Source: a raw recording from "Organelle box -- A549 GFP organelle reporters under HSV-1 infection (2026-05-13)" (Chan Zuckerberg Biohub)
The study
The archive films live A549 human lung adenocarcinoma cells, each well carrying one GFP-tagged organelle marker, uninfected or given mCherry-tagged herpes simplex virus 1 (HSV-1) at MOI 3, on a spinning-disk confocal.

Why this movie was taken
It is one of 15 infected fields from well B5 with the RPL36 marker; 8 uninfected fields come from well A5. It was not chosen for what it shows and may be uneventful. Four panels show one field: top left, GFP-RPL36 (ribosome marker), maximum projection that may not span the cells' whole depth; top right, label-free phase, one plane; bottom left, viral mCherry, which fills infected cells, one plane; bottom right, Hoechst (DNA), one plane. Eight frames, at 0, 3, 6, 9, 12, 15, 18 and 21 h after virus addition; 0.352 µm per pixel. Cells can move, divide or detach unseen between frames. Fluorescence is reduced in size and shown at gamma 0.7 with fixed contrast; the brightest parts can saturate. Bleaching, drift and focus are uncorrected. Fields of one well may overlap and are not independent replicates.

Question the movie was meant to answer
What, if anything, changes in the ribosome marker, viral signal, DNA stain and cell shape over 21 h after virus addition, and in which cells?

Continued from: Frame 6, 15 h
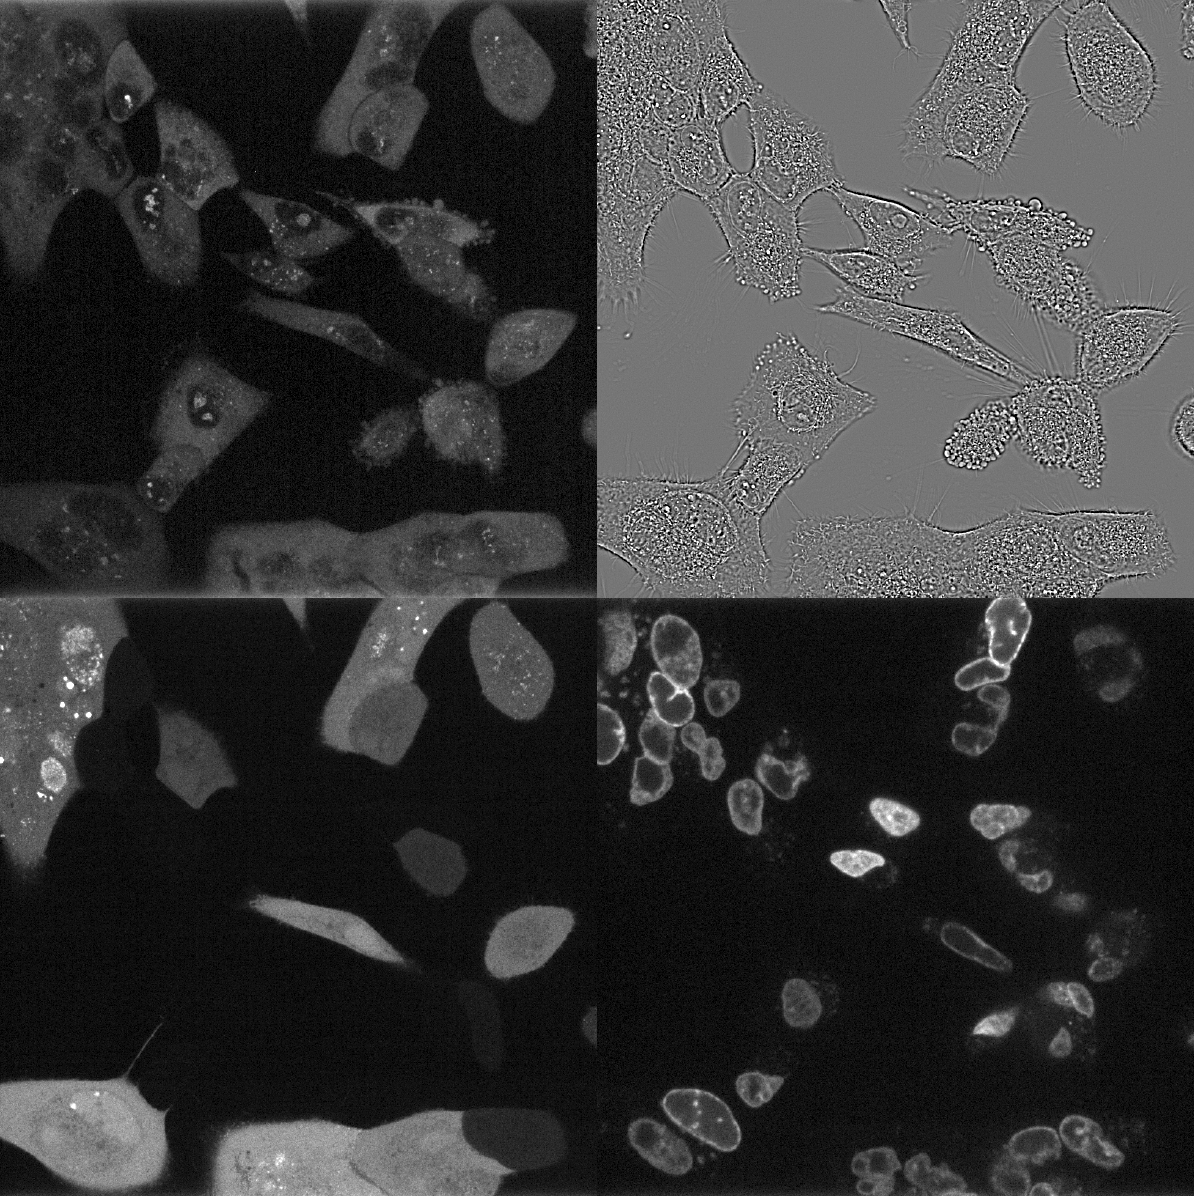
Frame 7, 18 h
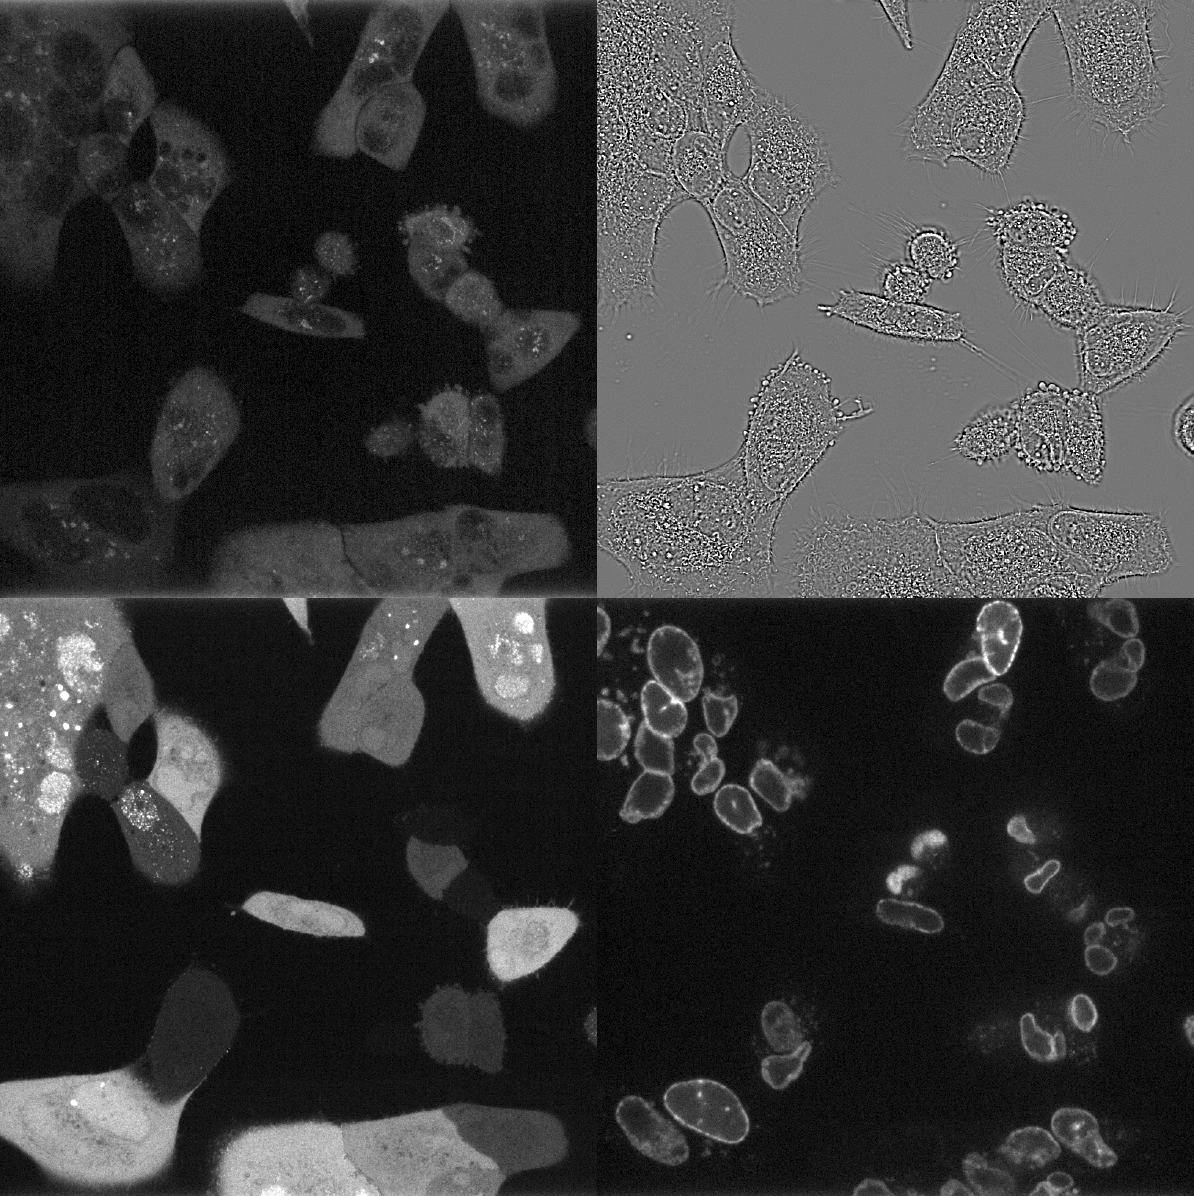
HSV-1 expression has now reached most cells that had held out, and their nucleoli fail as it does. The three cells around the small hole at upper left whose mCherry was absent or barely detectable at 15 h are now clearly positive, as is, faintly, the cell above the lower-left one. Their bright nucleoli have dwindled to faint specks, so hardly any compact nucleolus remains in the field, whereas uninfected cells keep theirs. In other HSV-1 work, ribosome-assembly factors leave nucleoli for virus-induced nuclear aggregates and ribosome supply falls (PMC12204162); that could explain this, though RPL36 reports location, not ribosome output.

The cell above the lower-left one now holds two nuclei in one faint mCherry outline. At 15 h it and a smaller cell below it were divided by a boundary, so these late-onset cells have probably fused. By contrast, the first infected cell has levelled off and the neighbour below has risen almost to match it, but a boundary persists, so the neighbour's own expression could account for this.

The upper-right cell has spread, with chromatin-rimmed nuclei and granular mCherry patches over them, so this pattern is not confined to the upper-left outline.

Two small central cells have instead rounded and blebbed, their chromatin drawn into crescents, their nucleoli gone and no clear mCherry. They may be starting to die, but earlier rounding proved reversible.

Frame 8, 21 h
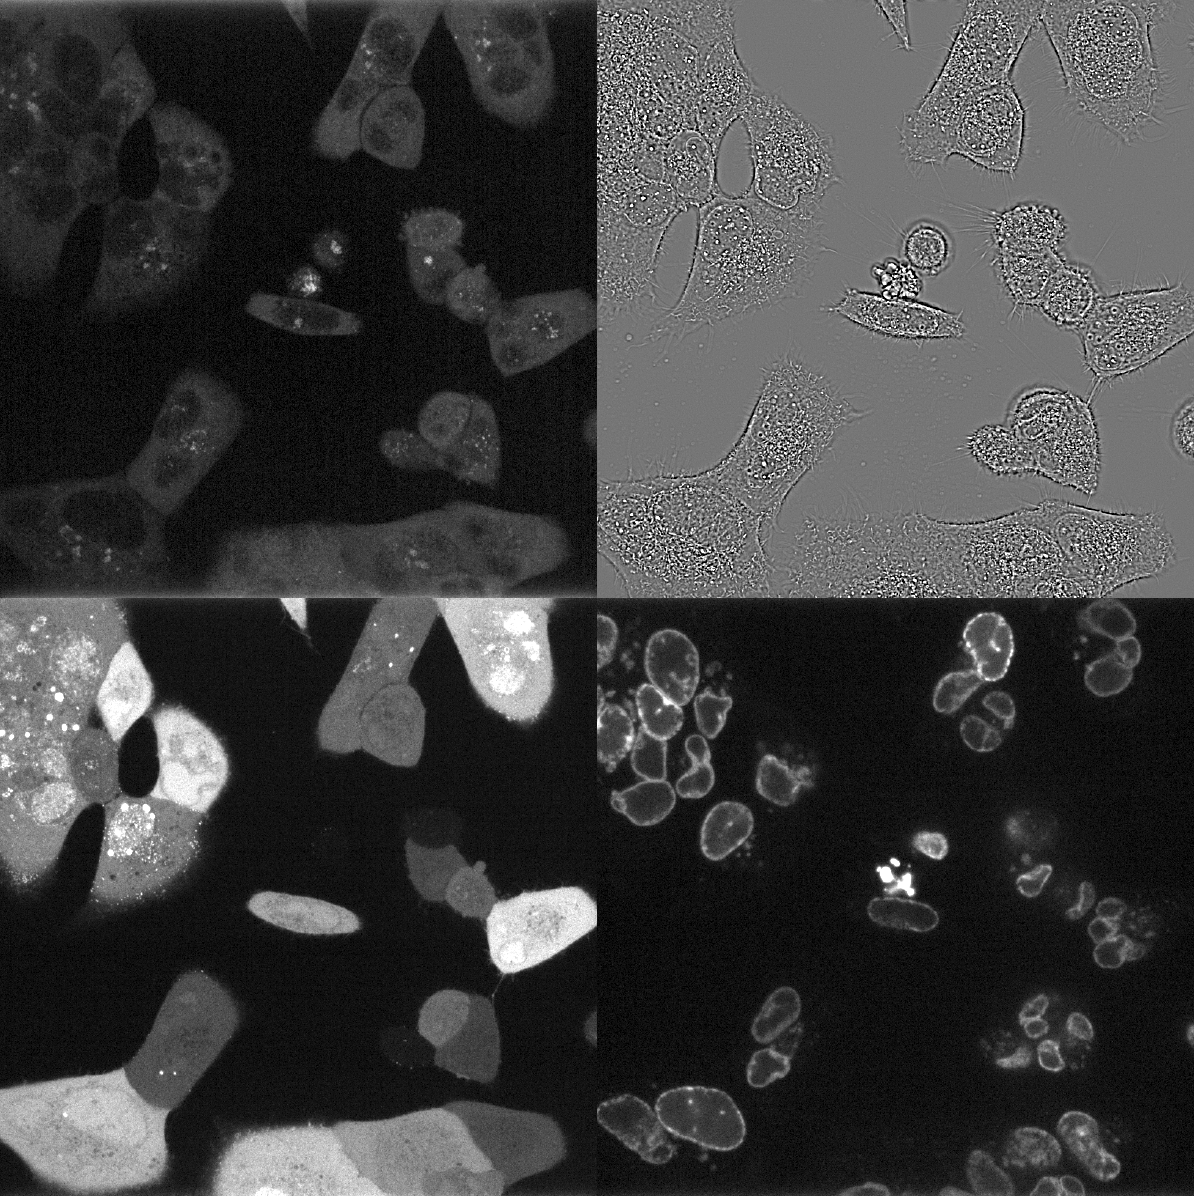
HSV-1 expression is still climbing in late-onset cells, while a cell without detectable mCherry dies. The lower of the two small central cells has broken into rounded bodies, with its DNA in dense, very bright clumps, as in apoptosis. Its upper neighbour is a smooth sphere with a compact nucleus and now a trace of mCherry, so it is probably infected and its fate is open. In other work immediate-early HSV-1 expression triggers apoptosis that later viral proteins block (PMC3185536); the dying cell may have stalled before making enough of them, or been stressed without infection.

Blebbing again proves reversible: the cell above the lower-left one and the lower right-hand pair have smoothed as their mCherry rose, one of the pair as a sphere. The cell above the small hole has brightened more than threefold and is now among the brightest, whereas the first infected cell and the central spindle cell have plateaued. Below the hole, a cell has spread, and larger mCherry bodies have joined the fine grains over its nucleus, probably growing protein assemblies.

No compact nucleoli have recovered. Cytoplasmic RPL36 has fallen to about half its 0 h level, while in uninfected cells it has held steady since 3 h. Bleaching therefore does not explain the loss; host shutoff or ribosome loss are likelier, though cell thickness may contribute.

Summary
A549 cells build 60S ribosomal subunits in nucleoli, and HSV-1, which has no ribosomes, must use this host machinery. At 0–3 h, RPL36 filled the cytoplasm and compact nucleoli, the sheet was closing its gaps, and one cell probably divided. At 6 h, one cell showed faint mCherry, chromatin pushed into a rim, and a shrunken nucleolus; its nucleus had looked mottled at 3 h. Other work attributes such rims to expanding viral replication compartments (PMC5378911). From 6 to 12 h the sheet pulled apart, many nuclei became lobed, and some cells blebbed before clear mCherry. Viral expression then appeared asynchronously, in most large cells by 12–15 h and in late ones by 18 h. Bright nucleoli became specks, chromatin hollowed, neighbouring cells probably fused, and mCherry built up over some nuclei as grains and larger bodies. Blebbing cells often smoothed again. By 21 h most surviving cells were mCherry-positive and adherent, cytoplasmic RPL36 had roughly halved, and a cell without detectable mCherry had fragmented as in apoptosis.

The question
This movie, set beside three uninfected fields, answers most of it. Viral signal rises from undetectable (0–3 h) through one faint cell (6 h) to most cells (21 h). RPL36 leaves compact nucleoli, nucleoplasm becomes less distinct from cytoplasm (ratio about 0.3 at 0 h, 0.6 at 12 h, 0.7 at 21 h), and DNA moves into rims. Uninfected cells keep compact nucleoli, a ratio near 0.35, steady cytoplasmic RPL36 from 3 h and textured nuclei, and spread to cover 96–100% of the field, while cover here falls from 88% to 48%. So retraction and RPL36 dimming go with the infected well, not with imaging. Cells not yet mCherry-positive also retract, bleb and sometimes fragment their nucleoli; infection below detection is likely but not shown. Only one well of each kind is compared, three-hour sampling blurs event order, and RPL36 does not measure translation.

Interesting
1. Nuclear lobing and reversible blebbing often come before obvious mCherry (9–12 h), and one blebbing cell beside the upper-left group has a fragmented nucleolus by 9 h but mCherry only at 15 h. Early infection may raise actomyosin contractility, as vaccinia does through RhoC and ROCK (PMC5425256). Quite sure of the sequence, unsure of the cause. Test: immediate-early viral reporter and a ROCK or myosin inhibitor, filmed every few minutes.

2. Infected cells probably fuse, some before the partner is visibly infected. Separate cells become one outline with two or more nuclei at the upper edge and lower edge (by 9 h), lower left (12 h), right (15 h) and above lower left (18 h), and the added upper-edge nucleus then loses its nucleolus. Other neighbours keep sharp boundaries, including the one below the first infected cell despite similar mCherry. In Vero cells, wild-type-like viruses form plaques without syncytia and small UL24 changes make them syncytial (PMC10535440), so strain matters. Moderately sure. Test: membrane label, dye transfer or photobleaching, and glycoprotein B-deficient virus.

3. Two small central cells, possibly sisters, lack mCherry and keep bright chromatin and nucleoli to 15 h. Both round up with crescent chromatin at 18 h; then one dies while the other gains only a trace of mCherry. They may die from stalled infection before viral apoptosis blockers build up. Quite sure of the death, unsure of the cause. Test: viral genome FISH, caspase reporter and caspase inhibitor.

